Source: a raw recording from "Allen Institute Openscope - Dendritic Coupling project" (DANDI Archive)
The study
Awake head-fixed mice, free to run on a wheel, view Gabor-patch sequences and natural movies, whose patterns are violated in later sessions. A dual-beam two-photon mesoscope records two depths of visual cortex at once, to ask whether coupling between apical dendrites and cell bodies depends on how well visual input matches predictions.

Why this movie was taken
It is one excerpt of many recordings, not chosen for its content; this one has no pattern violations. Male mouse 634402 (Cux2-CreERT2;Camk2a-tTA;Ai93, 133 days old), primary visual cortex; GCaMP6f in layer 2/3 pyramidal neurons brightens when calcium rises with activity. Left: nominal depth 46 µm, aimed at apical dendrites (may include upper somata). Right: 173 µm, aimed at cell bodies. Bright cells can ghost at the same spot in the other panel (crosstalk). Blank screen 0 to 9.9 s, then 'rotate' Gabor sequences to 42.6 s (four 0.3 s images, 0.3 s blank, every 1.5 s). Mean running speed 0 except 2 cm/s at about 17 to 19 s. 160 frames, about 0.27 s apart, each averaging 3 raw frames (11.2 Hz), so fast transients are blurred. Motion-corrected and denoised; contrast fixed but separate per panel. Scale not recorded.

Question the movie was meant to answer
What activity, if any, appears in each plane during blank screen and regular sequences, and is it related between planes?

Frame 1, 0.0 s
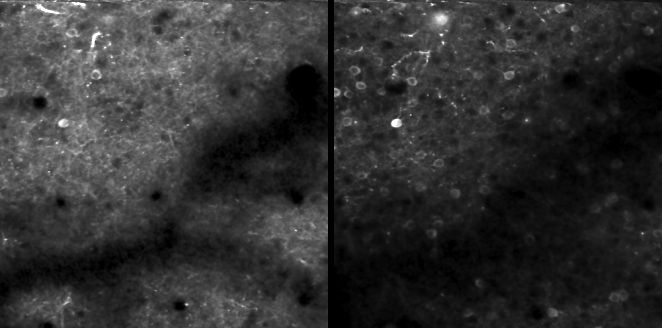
Layer 2/3 pyramidal neurons in this patch of visual cortex receive input from the eye's pathway mainly on basal and proximal dendrites near their cell bodies. Their apical tufts, which rise into layer 1, collect longer-range feedback that may carry context or expectation. Spikes and strong dendritic depolarization let calcium in, and GCaMP6f reports it with a lag and a decay of several hundred milliseconds. The experiment asks whether tuft and cell-body activity move together, first with a blank screen and then with predictable Gabor sequences.

At this moment the animal is still, the screen is blank, and most of the population looks quiet. In the deeper plane, scattered somata appear as dim rings because the indicator is excluded from their nuclei. The shallow plane is mostly fine neuropil of intermingled processes, with a few bright dendrite-like segments and an occasional ringed soma. Blood vessels, probably pial and penetrating, leave dark bands and holes where activity will be hard to read.

One soma is bright and filled at matching positions in both planes, so its shallow copy is probably crosstalk. A beaded, branching neurite also stands out in the deeper plane. A single frame cannot separate firing from high baseline calcium or heavy indicator expression.

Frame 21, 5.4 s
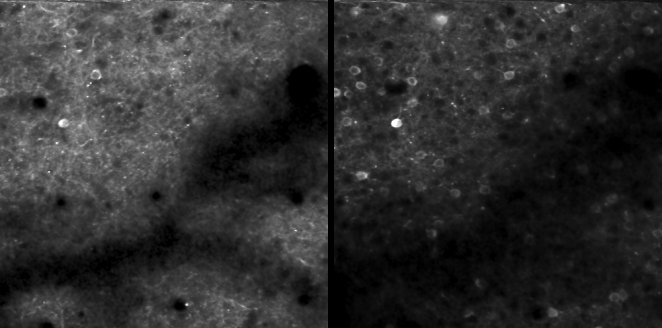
Without any patterned stimulus or running, a few layer 2/3 neurons are spontaneously active while most of the population stays near baseline. The deep beaded neurite and two thick shallow dendrites, a hooked one above the ringed soma and one at the field's edge, dim by 0.8 s, flare together near 1.9 s and again near 3.2 s, then fade almost completely by 5.4 s. Their brightness at the start was therefore calcium activity rather than heavy expression. The blurred deep soma nearby rises with each flare and decays more slowly. The pieces differ in shape, so crosstalk is unlikely; repeated shared timing favours apical and basal branches of that one neuron, with spikes spreading back into both. Coactive neighbours remain possible, and the frames do not trace a connection.

At 0.5 s a straight shallow dendrite beside the large vessel and short segments across it also flash together. One deep soma flares at 0.5 s, weakly near 3 s and most strongly at 4.5 s, consistent with spike bursts; its shallow copy is probably crosstalk. Another, beside the filled neuron, flares near 1.6, 3.5 and 5.1 s. The filled soma stays steadily bright, which fits high baseline calcium or indicator filling its nucleus better than discrete firing.

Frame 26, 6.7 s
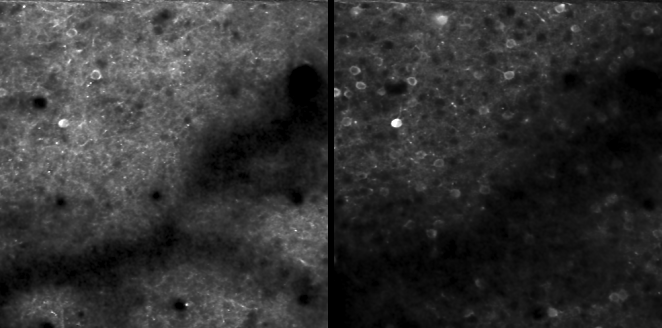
The blank-screen network is settling, and the clearest change is one neuron returning to rest. The deep soma that flared near 4.5 s is still bright at 5.4 s, drops sharply by 5.9 s and has nearly merged with the neuropil by 6.7 s. Spiking has probably stopped, so calcium is being pumped out and buffered and GCaMP6f is releasing its calcium. A second, fainter deep soma, just below the vessel gap and its brighter ringed neighbour, also dims, and the blurred deep soma keeps fading slowly.

In the shallow plane, a short process segment near the ringed soma brightens from about 6.2 s and is still visible at 6.7 s. A blurred body in the deep plane, close to it but not at the same spot, begins to brighten at the same time, as the two did near 3.6 s. They could be parts of one neuron, though shared input would look the same; the parent cell cannot be traced. Most other somata and the filled cell hold steady, so spontaneous activity remains sparse, with this pair as a faint candidate for coupling between planes.

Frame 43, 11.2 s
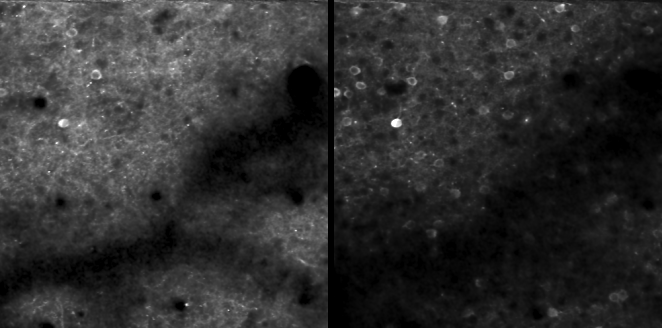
Two groups of shallow dendrites produce brief calcium events while the screen is still blank, and one of them has a partner in the deep plane. Between 7.0 and 7.8 s the segment near the ringed soma and an oblique process brighten together with the blurred deep body close by, then all fade by about 8.3 s. Their offset positions argue against simple crosstalk, so one neuron crossing both planes is plausible. At 7.2 to 7.5 s a second group, the short process beside the filled soma, a forked branch by the ringed soma and a spot below it, also flares, with no matching deep soma. These could be branches of one tuft filled by backpropagating spikes, or dendrites sharing input. An upper soma beside a vessel flares then too.

Around 9.1 to 9.6 s a cluster of puncta, perhaps spines or varicosities, and a small soma-like upper cell brighten and fade by about 10.4 s; they start before the stimulus. The second group flares again at 10.7 s, late in the first Gabor sequence, but it had already flared without one. By 11.2 s one small deep spot has brightened. One occurrence cannot establish a visual response, and the quiet majority may prefer other positions or orientations.

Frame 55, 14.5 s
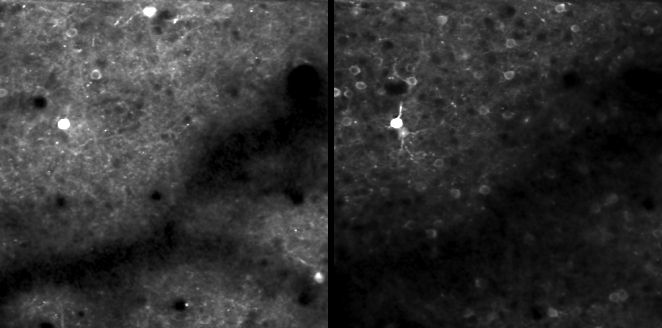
The network shifts from isolated flickers to a strong, synchronous burst between 13.9 and 14.5 s. In the deep plane, the filled neuron jumps above its steady level, and a thick dendrite and finer branches around it light up. This fits spikes invading its dendrites, although the lower arbor may belong to an out-of-focus neighbour. Its high baseline therefore coexists with discrete firing. Its shallow copy brightens at the same moment and carries the arbor only as a faint trace, in the roughly one-fifth proportion shown by other deep cells, which supports crosstalk.

The upper soma beside the vessel, which flared at 7.5 s, fires far more strongly and fills its side processes, and another compact shallow cell also flares. Neither has a deep counterpart, so they are probably upper neurons firing in their own right. A fourth sequence has barely begun, so late responses to the third or a spontaneous event are likelier than a response to it. The mouse is not yet running.

Earlier, the small deep spot peaks near 13.1 s and fades, with a faint shallow match that is probably crosstalk. A structure beside the large vessel flashes at 13.4 to 13.7 s.

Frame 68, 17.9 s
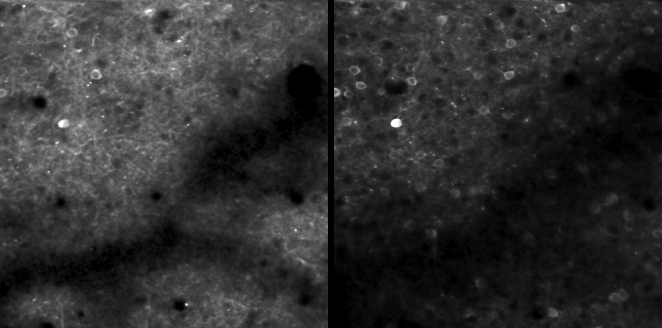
The synchronous burst dies away, and its cells recover at different rates. The filled deep neuron's branches fade most by 15.0 s and the surrounding arbor by about 16.1 s, whereas its soma, at the display limit in the burst, dims only gradually and is still above its old level at 17.9 s. Its shallow copy dims in step, as crosstalk should. The upper soma beside the vessel likewise loses its side processes before its body fades. Thin dendrites probably clear calcium faster because they have more membrane per volume. The compact shallow cell is almost gone by 16.9 s.

Other neurons fire briefly on their own: a deep soma by the vessel gap peaks near 15.5 s and is nearly gone by 16.1 s, and another deep soma farther off brightens around then. Shallow branches in another patch flash near 15.0 s. No clear match appears between planes.

The fifth and sixth sequences start without recreating the burst, making a repeated, reliable visual response less likely. Slow running has produced no obvious population-wide rise so far.

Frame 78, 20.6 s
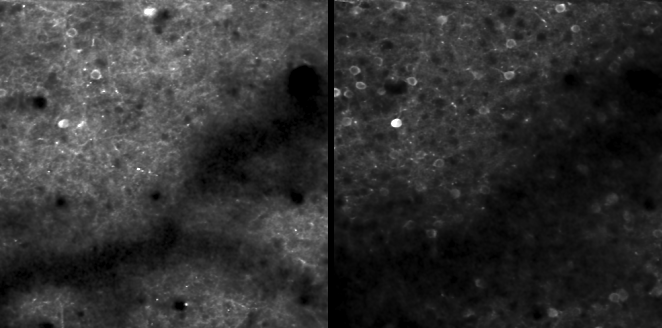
Shallow dendrites become active again in two staggered groups, while most deep somata stay near baseline. By 19.8 s, during the seventh sequence and just after running stops, a spot and a short segment flanking the ringed shallow soma light up with a thick oblique process farther away, then fade together. From about 20.3 s a different set, the short process beside the filled soma with the forked branch and the spot below the ringed soma, rises together, more weakly, as it did at 7.5 and 10.7 s. Stable membership within each set fits two parent neurons firing at different moments, although shared input remains possible. A row of puncta brightens at about the same time, too early to be a response to the eighth sequence.

The upper soma beside the vessel, the one that burst at 14.5 s, fires again at 18.7 and 20.1 s and is starting to dim at 20.6 s, without an obvious deep match. Near 20.1 s, shallow branches and fine deep processes at the far lower edge of the field brighten together briefly. Their offset positions argue against simple crosstalk, so they are a candidate for coupling between depths, though shared input is equally possible.

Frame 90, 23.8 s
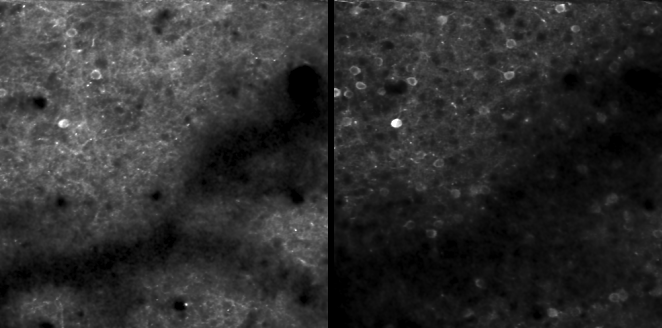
Shallow dendrites return toward baseline, and the eighth to tenth Gabor sequences recruit no new synchronous burst. The row of puncta loses most of its signal by 21.1 s and is barely visible by 21.7 s, as are the bright spots around the ringed soma. This quick loss fits calcium being cleared from small compartments after brief input or spiking. The upper soma beside the vessel also dims at 21.1 s and is nearly lost in the neuropil by 21.7 s, with no deep counterpart.

The short process beside the filled soma behaves differently: it dims at 21.1 s, brightens again near 21.7 s and fades by 22.2 s. The fork and spot that rose with it at 20.6 s do not follow, so this process can also be driven locally, or belongs to another cell with partly shared input. The rebound comes around the end of the eighth sequence and does not recur after the ninth, so a locked visual response is unlikely.

In the deep plane, a blurred soma at the edge of the vessel shadow brightens from 21.9 s, peaks near 22.2 s and settles at a raised level, and the blurred body active at 7.5 s flares briefly near 23.3 s. Neither has an evident shallow partner this time.

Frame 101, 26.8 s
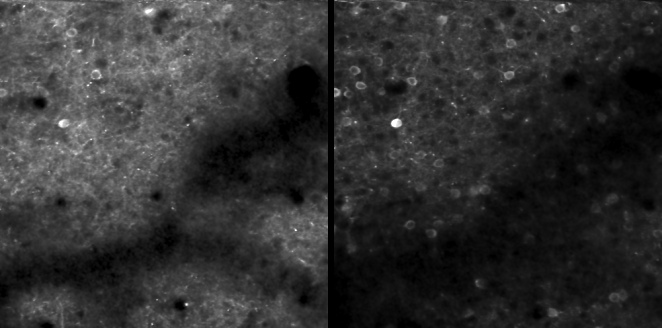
Individual cells and processes keep firing in brief, staggered events, now in both planes, without another synchronous burst. In the shallow plane, the row of beads past the filled soma that was lit at 20.6 s lights up together again by 24.9 s, stays bright at 25.2 s and is nearly back to its faint baseline by 26.2 s. Its regular beading fits varicosities along a local pyramidal axon or a thin dendrite with bright spines; the frames cannot decide. It is already bright as the eleventh sequence begins, too early to be a clear response to it.

The upper soma beside the vessel flares at 25.7 to 26.0 s, dims by 26.5 s and is rising again at 26.8 s, with no matching deep soma, so it is probably spiking itself in short bouts. In the deep plane, a ringed soma below the main cluster brightens briefly, peaking at 26.5 s, and another farther away does so at 26.2 s. The blurred soma at the vessel shadow's edge strengthens again near 25.7 s. These modest rises come late in or just after the eleventh sequence, but one occurrence cannot show visual driving. Their shallow partners, if any, are not evident.

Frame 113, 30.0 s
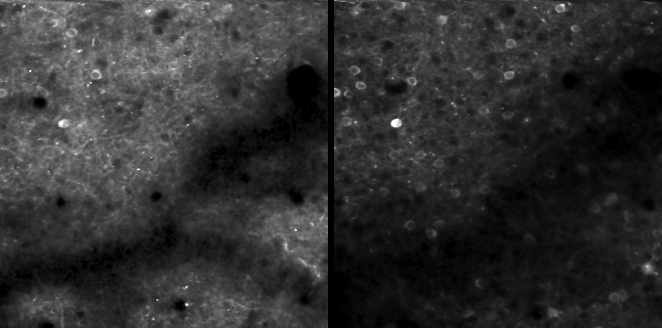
Activity rises at both depths in two places, but only one is a convincing candidate for dendrite–soma coupling. At 28.1 to 28.4 s a forked shallow branch near the ringed soma, a spot below it and the short process beside the filled soma flare together, as before, which strengthens the case that they share a parent. In the deep plane the soma beside the filled neuron and a process next to it light up at 28.4 s. This is not the blurred soma that flared with the beaded neurite, and it fired near 1.6, 3.5 and 5.1 s while the shallow group stayed quiet; the group flared at 7.5 and 10.7 s without it. Chance overlap is therefore likelier than coupling. The short process began rising at 27.8 s, so local input may contribute.

By 30.0 s, a long shallow dendrite at the far edge and a deep soma with short dendrites flare together. Crosstalk explains the shallow glow directly over the soma but not the shallow segments lying away from it, so one neuron or shared input is likely; no connection is traced. The flare falls within the fourteenth sequence, but one event cannot show visual drive. Another deep soma flares at 28.4 to 28.9 s with no evident shallow partner.

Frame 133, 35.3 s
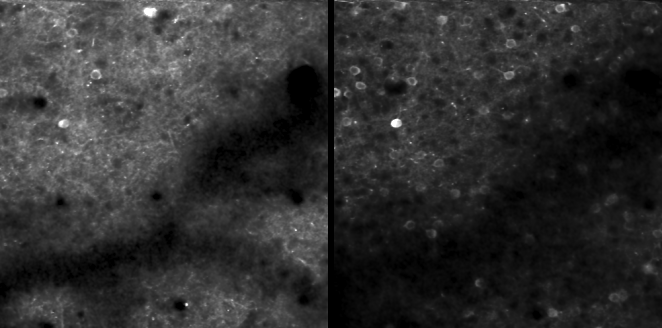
The depth pairing at the far edge of the field repeats twice, strengthening the case for dendrite–soma coupling there. After 30.0 s the shallow dendrite loses most of its rise within about 0.3 s, while the deep soma falls by only half in that time and fades by 30.8 s, as expected if thin branches clear calcium faster. Both flare again at 32.9 s and at 34.3 to 34.5 s, with the deep soma's short dendrites. Spikes spreading through one neuron would explain this, though shared input remains possible. All three joint flares come about 0.5 s into a sequence, the fourteenth, sixteenth and seventeenth, but the fifteenth and all earlier ones lack a comparable flare. A visual contribution is possible but not reliable.

At 31.8 s the forked shallow branch, the spot below it and the short process beside the filled soma flare together again, then vanish by 32.6 s. The soma beside the filled neuron stays quiet, so the 28.4 s overlap was probably chance, and the group's own parent is probably outside the imaged planes.

The upper soma beside the vessel fires near 30.8 s and for longer from 34.0 to 35.3 s, while a ringed deep soma flares at 33.5 to 34.5 s. Neither has an evident partner at the other depth.

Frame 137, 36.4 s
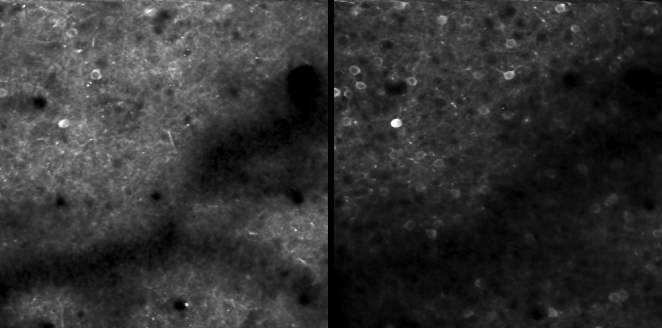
The most active cells are now recovering, and a different dendrite takes over. The upper soma beside the vessel, bright at 35.3 s, fades steadily through the eighteenth sequence and is nearly back in the neuropil by 36.4 s. That gradual fall over about a second fits spiking having stopped, with calcium being cleared and GCaMP6f letting go of it. At the far edge, the deep soma loses its flare by 35.6 to 35.9 s, while its candidate shallow dendrite has already returned to its usual faint resting signal.

At 36.4 s, a straight shallow dendrite beside the large vessel's shadow brightens within one frame, after staying faint until 36.1 s, and a short segment across the vessel rises with it. The length that lights together suggests a branch-wide event, from backpropagating spikes or strong local input. The same pieces flashed at 0.5 s with the screen blank, so they do not need a Gabor image to fire, even though this rise falls late in a sequence. A deep ringed soma some distance away also brightens at 36.4 s, but it was quiet at 0.5 s, so this single coincidence cannot link them.

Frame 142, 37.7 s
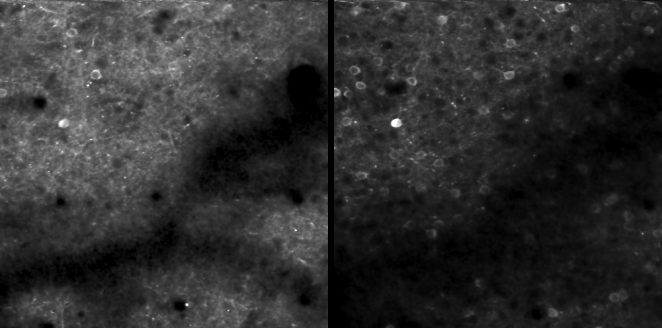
Several dendrites and two deep neurons fire almost together as the eighteenth sequence ends, then the network quiets. The straight shallow dendrite peaks along its whole visible length at 36.7 s, is much dimmer by 36.9 s and leaves only a faint trace by 37.7 s. Segments across the vessel and a curved one farther on peak with it, the same set that flashed at 0.5 s, so one wide arbor passing through the plane is credible. A diffuse patch of neuropil brightens too, so shared input remains possible.

The deep soma below the filled neuron that burst at 4.5 s, inconspicuous at 36.4 s, flares with short processes at 36.7 s, probably a spike burst invading its proximal dendrites. It fades more slowly, remaining faintly visible at 37.7 s, as expected of a larger compartment. Its weak shallow spot at the same position is probably crosstalk. The deep ringed soma also peaks at 36.7 s, then drops by 36.9 s.

The shared timing links the depths only loosely. The soma below the filled neuron also rose with these dendrites at 0.5 s, but its largest burst, at 4.5 s, came without them, and no connection is traced. The nineteenth sequence, under way from about 36.9 s, brings no comparable burst.

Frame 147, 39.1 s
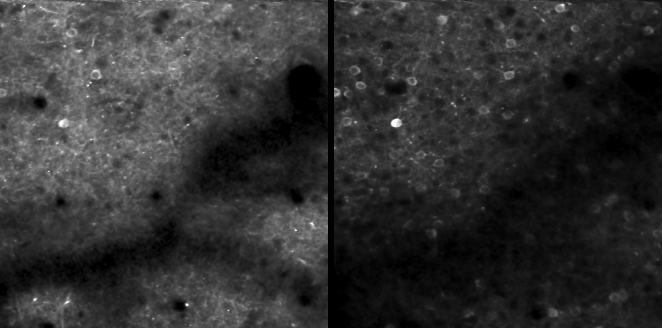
Most of the network stays near baseline, while shallow dendrites along the lower edge of the field, beyond the large vessel, become active. Two short, bright segments there rise from the neuropil by 38.8 s and are brightest at 39.1 s. Their shared timing fits branches of one neuron carrying backpropagating spikes, or neighbouring dendrites sharing input. The deep plane shows no clear flare at the matching position, but that area is dark, probably from vessel shadowing, so a silent soma cannot be inferred. The twentieth sequence begins near 38.4 s, so the rise could be visual, but one occurrence cannot show it.

Elsewhere beyond the vessel, a shallow spot brightens at 38.0 to 38.3 s and then weakens, so this small compartment probably had its own brief event. In the deep plane, a faint round soma next to a steady crescent-shaped one flares at 38.0 s and is nearly gone by 38.5 s, a single short event without an evident shallow partner. The deep soma that burst at 36.7 s keeps fading to about 38.3 s, consistent with calcium clearance. The shallow group around the ringed soma stays quiet.

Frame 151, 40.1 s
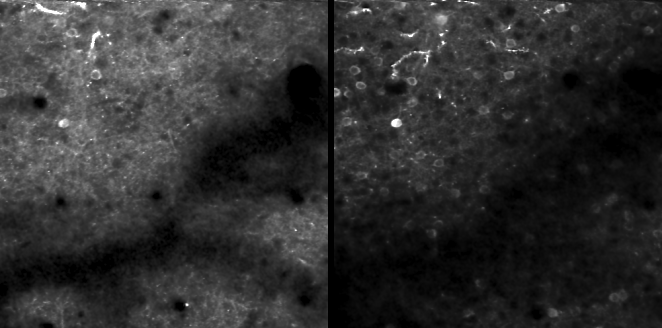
Dendrites at both depths light up almost together, the strongest event so far and the best support yet for coupling within one neuron. At 39.6 s the thick shallow process at the field's edge and the deep branches are all just beginning to rise; by 39.9 s they are bright with the hooked shallow dendrite near the ringed soma, the deep beaded neurite from the opening and many separate segments spread around the blurred deep soma. All are bright at 40.1 s, when that soma is clearly brighter too. Branches passing in and out of two thin planes would give such a broken arbor, so a spike burst filling basal and apical dendrites is likely. Taken over the arbor, shallow and deep parts rise in step, each near a tenth of its peak at 39.6 s and three quarters at 39.9 s, so at this frame rate neither depth visibly leads. A tuft-driven spike is therefore neither shown nor excluded, and synchronized neighbours remain possible. Onset precedes the twenty-first sequence.

Separately, the deep soma beside the filled neuron, the one below it and another farther away flare at 39.6 s and have mostly recovered by 40.1 s. The lower-edge shallow segments had already faded by 39.6 s.

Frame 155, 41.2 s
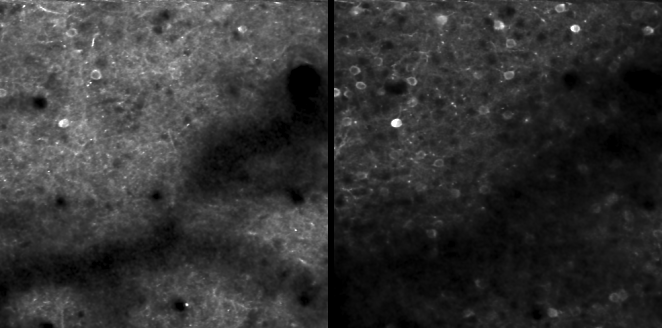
The large dendritic event ends while a different set of deep neurons begins to fire. The deep arbor stays lit through 40.4 s, drops sharply by 40.7 s and leaves only a faint trace by 41.2 s. The hooked shallow dendrite and the edge process dim more gradually, perhaps because thicker branches clear calcium more slowly or carried a larger load, though display saturation could exaggerate this. The blurred deep soma peaks near 40.4 s and stays relatively bright, as it did after the opening flares. It therefore remains the best candidate parent, but this does not show where the event began.

Late in the twenty-first sequence, a deep soma far from the arbor flares by 40.9 s. Its matching shallow spot appears at the same moment and is probably crosstalk. A second deep soma brightens by 41.2 s with only a weak shallow copy, while another near the field's edge rises more modestly. Fine deep processes at the opposite edge also light up. In the shallow plane, segments across the vessel that fired at 36.7 s brighten again at 41.2 s, more weakly, with only a slight rise in the straight dendrite. Staggered spike bursts, perhaps sharing some input, fit this timing; one sequence cannot show visual drive.

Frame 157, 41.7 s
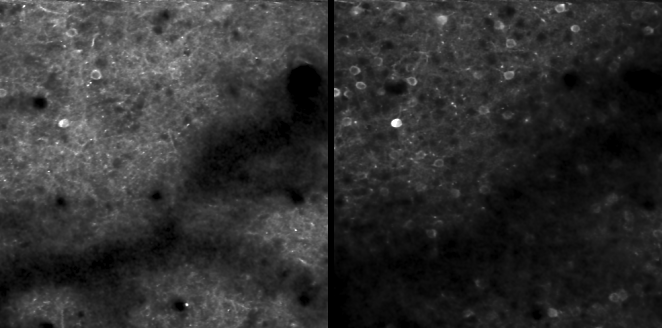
The deep neurons that fired late in the twenty-first sequence are recovering, and no new group visibly replaces them, apart from one small deep structure that flashes at 41.5 s and is fading at 41.7 s. The far deep soma dims sharply by 41.5 s and shows only a ring by 41.7 s. The second flaring soma and the one near the field's edge also fall, as do the fine deep processes at the opposite edge. Such loss within about half a second suggests short spike bursts that have ended, leaving calcium to be cleared. The far soma's shallow copy is lost by 41.5 s as its deep source drops, which supports crosstalk rather than dendritic activity.

The hooked shallow dendrite near the ringed soma keeps fading more slowly, while the blurred deep soma remains relatively bright. This is compatible with the shared event ending in one neuron, but adds no new proof of a connection. The twenty-second sequence began near 41.4 s, so 41.7 s is early for judging a GCaMP6f response to it.

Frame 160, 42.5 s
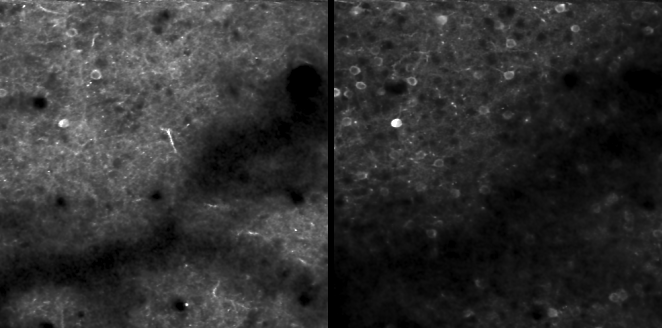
A set of widely spaced shallow dendrites fires together as the twenty-second sequence nears its end. The straight dendrite beside the large vessel, faint through 42.3 s, lights along its visible length by 42.5 s, together with short segments across the vessel and a curved segment nearer the lower edge. This abrupt, shared onset fits backpropagating spikes entering a tuft that weaves through the thin plane, or common input to several dendrites.

The same pieces lit together at 0.5 and 36.7 s, and part of the set weakly at 41.2 s, so one parent neuron is now credible, although no connection is traced. The three flares during stimulation each came 1.0 to 1.3 s into a sequence, after the fourth image began, but the first came during the blank screen and most sequences evoked none. The set can therefore fire spontaneously, and visual drive is unproven.

No deep partner is clear. The soma below the filled neuron brightens modestly now and also rose at 0.5 and 36.7 s, but it fired strongly at 4.5 s and again at 39.6 s without these dendrites. Vessel shadow dims much of the area beneath them, and the true parent soma may lie outside the plane.

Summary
Layer 2/3 pyramidal neurons fire sparse spike bursts; calcium enters their somata and dendrites, GCaMP6f reports it, and clearance returns them to baseline. During the blank screen (0 to 9.9 s), a deep beaded neurite, two thick shallow dendrites and a blurred deep soma flared together near 1.9 and 3.2 s, a separate deep soma flared most strongly near 4.5 s, and shallow segments flashed at 7.5 s, some with a blurred deep body. During the Gabor sequences, most cells stayed quiet while changing small groups fired. The filled deep neuron and its surrounding arbor lit up at 13.9 to 14.5 s, along with upper neurons; fine branches dimmed before somata. Slow running at 17 to 19 s brought no obvious general rise. A far-edge soma and shallow dendrite flared together at 30.0, 32.9 and 34.5 s. The largest event, at 39.6 to 40.4 s, again involved the beaded neurite. A straight shallow dendrite fired with distant segments at 0.5, 36.7 and 42.5 s, without a clear deep partner.

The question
This movie answers partly. Activity clearly occurs in both planes with the screen blank and during sequences. No cell or dendrite responded reliably: averaged over the repeats, none of nearly 200 active spots followed the sequence beyond chance, though 21 repeats would miss rare or weak drive, and one short blank period cannot show whether sequences changed overall activity. Some activity is related between planes. The best case is the beaded arbor with its shallow dendrites and blurred soma, at 1.9, 3.2 and 40.1 s; in another recording of this mouse 28 days earlier, similarly placed shallow and deep branches also light up together. The far-edge pair comes next. Differing shapes and positions argue against crosstalk, so neurons spanning both depths are likely, though shared input remains possible. Many other events had no visible partner. The filled cell's matching shallow spot is probably crosstalk, which passes about a fifth of a deep cell's signal.

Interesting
First, a shallow group near the ringed soma flared together at 7.5, 10.7, 28.4 and 31.8 s. A deep soma fired with it only at 28.4 s and often fired without it, so that pairing was probably chance. In layer 5, almost all tuft events are also seen in the soma (PMC6974354), so its parent may simply lie outside the planes. Confidence is moderate that the group is one neuron and low about its soma; tracing the arbor in a volume stack would test this.

Second, the filled neuron combines persistently high signal with a large burst near 14.5 s. No equally filled cell is evident there in the recording 28 days earlier, though the plane may differ. Indicator entering its nucleus or chronic calcium load could mean a stressed cell, although it still fires. The burst is clear and its cause uncertain; long-term imaging and a nuclear marker would help.

Third, the far-edge pair flared about 0.5 s into three of four successive sequences, but in none before. It may be weakly visually driven for a while, or the timing may be chance. Confidence in visual drive is low; trial-aligned averages over the full session, compared with shuffled times, would test it.

